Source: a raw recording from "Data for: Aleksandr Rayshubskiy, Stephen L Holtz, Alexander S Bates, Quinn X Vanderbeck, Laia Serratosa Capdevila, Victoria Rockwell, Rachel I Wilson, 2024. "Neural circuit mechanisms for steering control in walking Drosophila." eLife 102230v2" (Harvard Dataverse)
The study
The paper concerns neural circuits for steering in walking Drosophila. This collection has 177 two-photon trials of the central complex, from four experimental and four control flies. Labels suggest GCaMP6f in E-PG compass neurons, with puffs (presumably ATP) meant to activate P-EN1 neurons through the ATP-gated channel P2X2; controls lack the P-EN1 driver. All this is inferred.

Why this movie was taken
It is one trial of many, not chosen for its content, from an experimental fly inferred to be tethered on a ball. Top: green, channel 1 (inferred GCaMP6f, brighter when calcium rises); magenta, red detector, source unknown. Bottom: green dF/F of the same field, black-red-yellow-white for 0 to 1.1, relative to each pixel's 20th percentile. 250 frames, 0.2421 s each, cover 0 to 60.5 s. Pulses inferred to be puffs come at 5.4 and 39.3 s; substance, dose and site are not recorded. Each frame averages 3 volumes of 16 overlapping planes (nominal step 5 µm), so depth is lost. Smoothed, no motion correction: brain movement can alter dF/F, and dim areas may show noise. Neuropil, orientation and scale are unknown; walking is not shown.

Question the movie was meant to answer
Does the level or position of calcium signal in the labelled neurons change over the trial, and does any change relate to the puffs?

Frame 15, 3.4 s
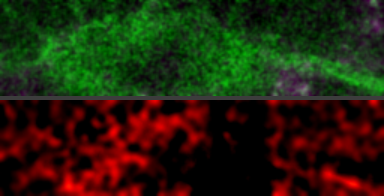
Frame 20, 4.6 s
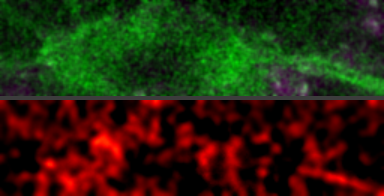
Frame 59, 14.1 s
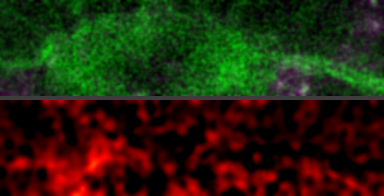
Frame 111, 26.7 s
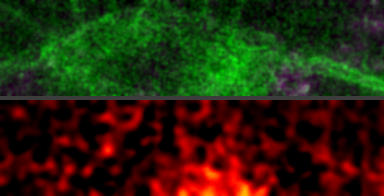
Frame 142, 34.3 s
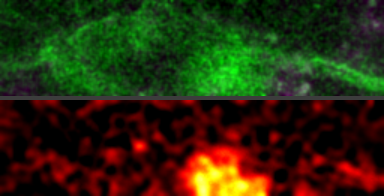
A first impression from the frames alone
Both puffs place E-PG calcium at the same site, from different starting states, before it climbs. Seen: before puff 1 the weak activity was in the opposite limb. Before puff 2 the signal had been high in the same zone and was fading. Both times dF/F erupts low in the zone within about 0.3 s and saturates. It then climbs over the next few seconds, as the two brightest low bands in the kymograph show. Established: P-EN1 neurons excite E-PG neurons at offset positions, which should shift the bump relative to where it was. Inference: a fixed destination fits local ATP overwriting the bump at one address better than a constant angular shift. The later climb would then be the network or a turn carrying the bump away. Two puffs in one trial cannot prove this.

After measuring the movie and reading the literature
Each puff resets the fly's compass similarly
After 16 of 16 logged puffs (presumably ATP) in four trials from two experimental flies, the fly's compass signal peaked at nearly the same place within that fly wherever it had been before, as the source paper's Methods already say.

The fly's compass is a patch of active E-PG neurons that moves around a ring as the fly turns. The question was whether two puffs put that patch at the same place although it began in different places.

What could not be tested comes first. The files do not record substance or pipette site, puffs at different bridge sites could not be compared, and only one control trial and two experimental flies were seen. Walking is not shown.

In the main movie, 2 of 2 puffs did it. Before the first there was weak activity in the left limb, before the second a fading patch in the right. One frame after each pulse calcium rose low in the right limb, with patch centres about 5 pixels apart and steps larger than any of 189 windows away from puffs. Drift was small and the red channel did not step. The white is display range.

In three trials of fly 22, 14 of 14 puffs did the same. Peaks landed within 5 by 8 pixels while starts were spread over the ring (SD 76 pixels; slope -0.004, 95% -0.014 to 0.005), at a site the patch seldom occupied otherwise. Clear activity on the far side fell by more than half in 6 of 6 puffs. In the driverless control 1 of 7 puffs coincided with a rise, and that rise began before the pulse.

Some measurements pull the other way. The patch's centroid in fly 22 varied over 27 pixels and leaned towards where the patch had been, although its slope does not differ from zero. Four of the 16 puffs began with the patch already near the landing limb. The ring is cut at the bottom edge: puff 1 peaks on the last row, and the arc-bin slope is flattered by this. Averaging three volumes over depth blurs both position and time, but cannot create steps locked to pulses in one genotype.

The climb is real but not special to puffs; it occurs unpuffed here and in trial 32. After puff 2 the patch returned close to its earlier place, but across suitable puffs only 4 of 8 had returned within 2-4 s.

The likely cause, an inference, is that one pipette drives the same P-EN1 columns each time. The source paper says so: 'In a given experiment, we noticed that the bump tended to jump to the same location in every trial'. It also reports the jump, its return in 40% of trials and the control. The first reader was right apart from tying the climb to the puffs, and the finding is already published; a rough slope is all that is added.

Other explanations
1. Constant angular shift: peak slope near 0 over 14 fly 22 puffs speaks against; about 2%. A mostly fixed destination with a small pull from the old position remains possible (centroid result); about 15%, as a variant of the main reading. 2. Direct ATP, pressure or movement effect on E-PG neurons: control 1 of 7, with the rise starting before the pulse; no red step and little drift in the main movie; about 3%, but one control trial of one fly is thin. 3. Coincidence: 16 of 16 above every non-puff step; below 1%. In trial 4 the rise at 59.1 s, by the frame-level threshold, began 0.03 s early, within one frame. 4. Cropping makes the destination look fixed: the arc-bin slope of -0.01 over 16 puffs is inflated by this, since the lowest visible bin is a ceiling. Fly 22's peaks lie 10-18 px inside the edge, so cropping does not explain them; it may for puff 1 in the main movie. 5. A driven second patch added to the bump: in 6 of 6 clear cases the old patch dropped, favouring replacement.

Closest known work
Nearest, opened: PMC12279373, the source; same preparation and same finding in words. Left as new: only the slope and spread, from two flies. PMC5440168 (opened): P-EN activation excites E-PG neurons; optogenetic, dissected brain, no bump relocation to a set address in the passages read. PMC10881397 (opened): ATP on P2X2-expressing PFL2 cells in the bridge drives turning; different cells. Green et al. 2019, cited by the source for the procedure, was not found by search and two ids tried from memory were not in the collection; not checked.

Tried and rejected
Climb as puff-specific: rejected (unpuffed climbs). Climb as a general return: 4 of 8, not shown. Motion and red-channel artefacts: no step in the main movie; fly 22 drifts more (SD 1.1-2.5 px, max 9.4), too little to carry a patch across the ring, but comparable with the few-pixel spread of its peaks. Dim tissue contaminated dF/F ratio centroids, so absolute dF was used. A 95th-percentile criterion that let puff windows into its own null passed only 11 of 15 experimental puffs; replaced by the null excluding them (16 of 16). First script failed; the truncated lag analysis in a check is unused.

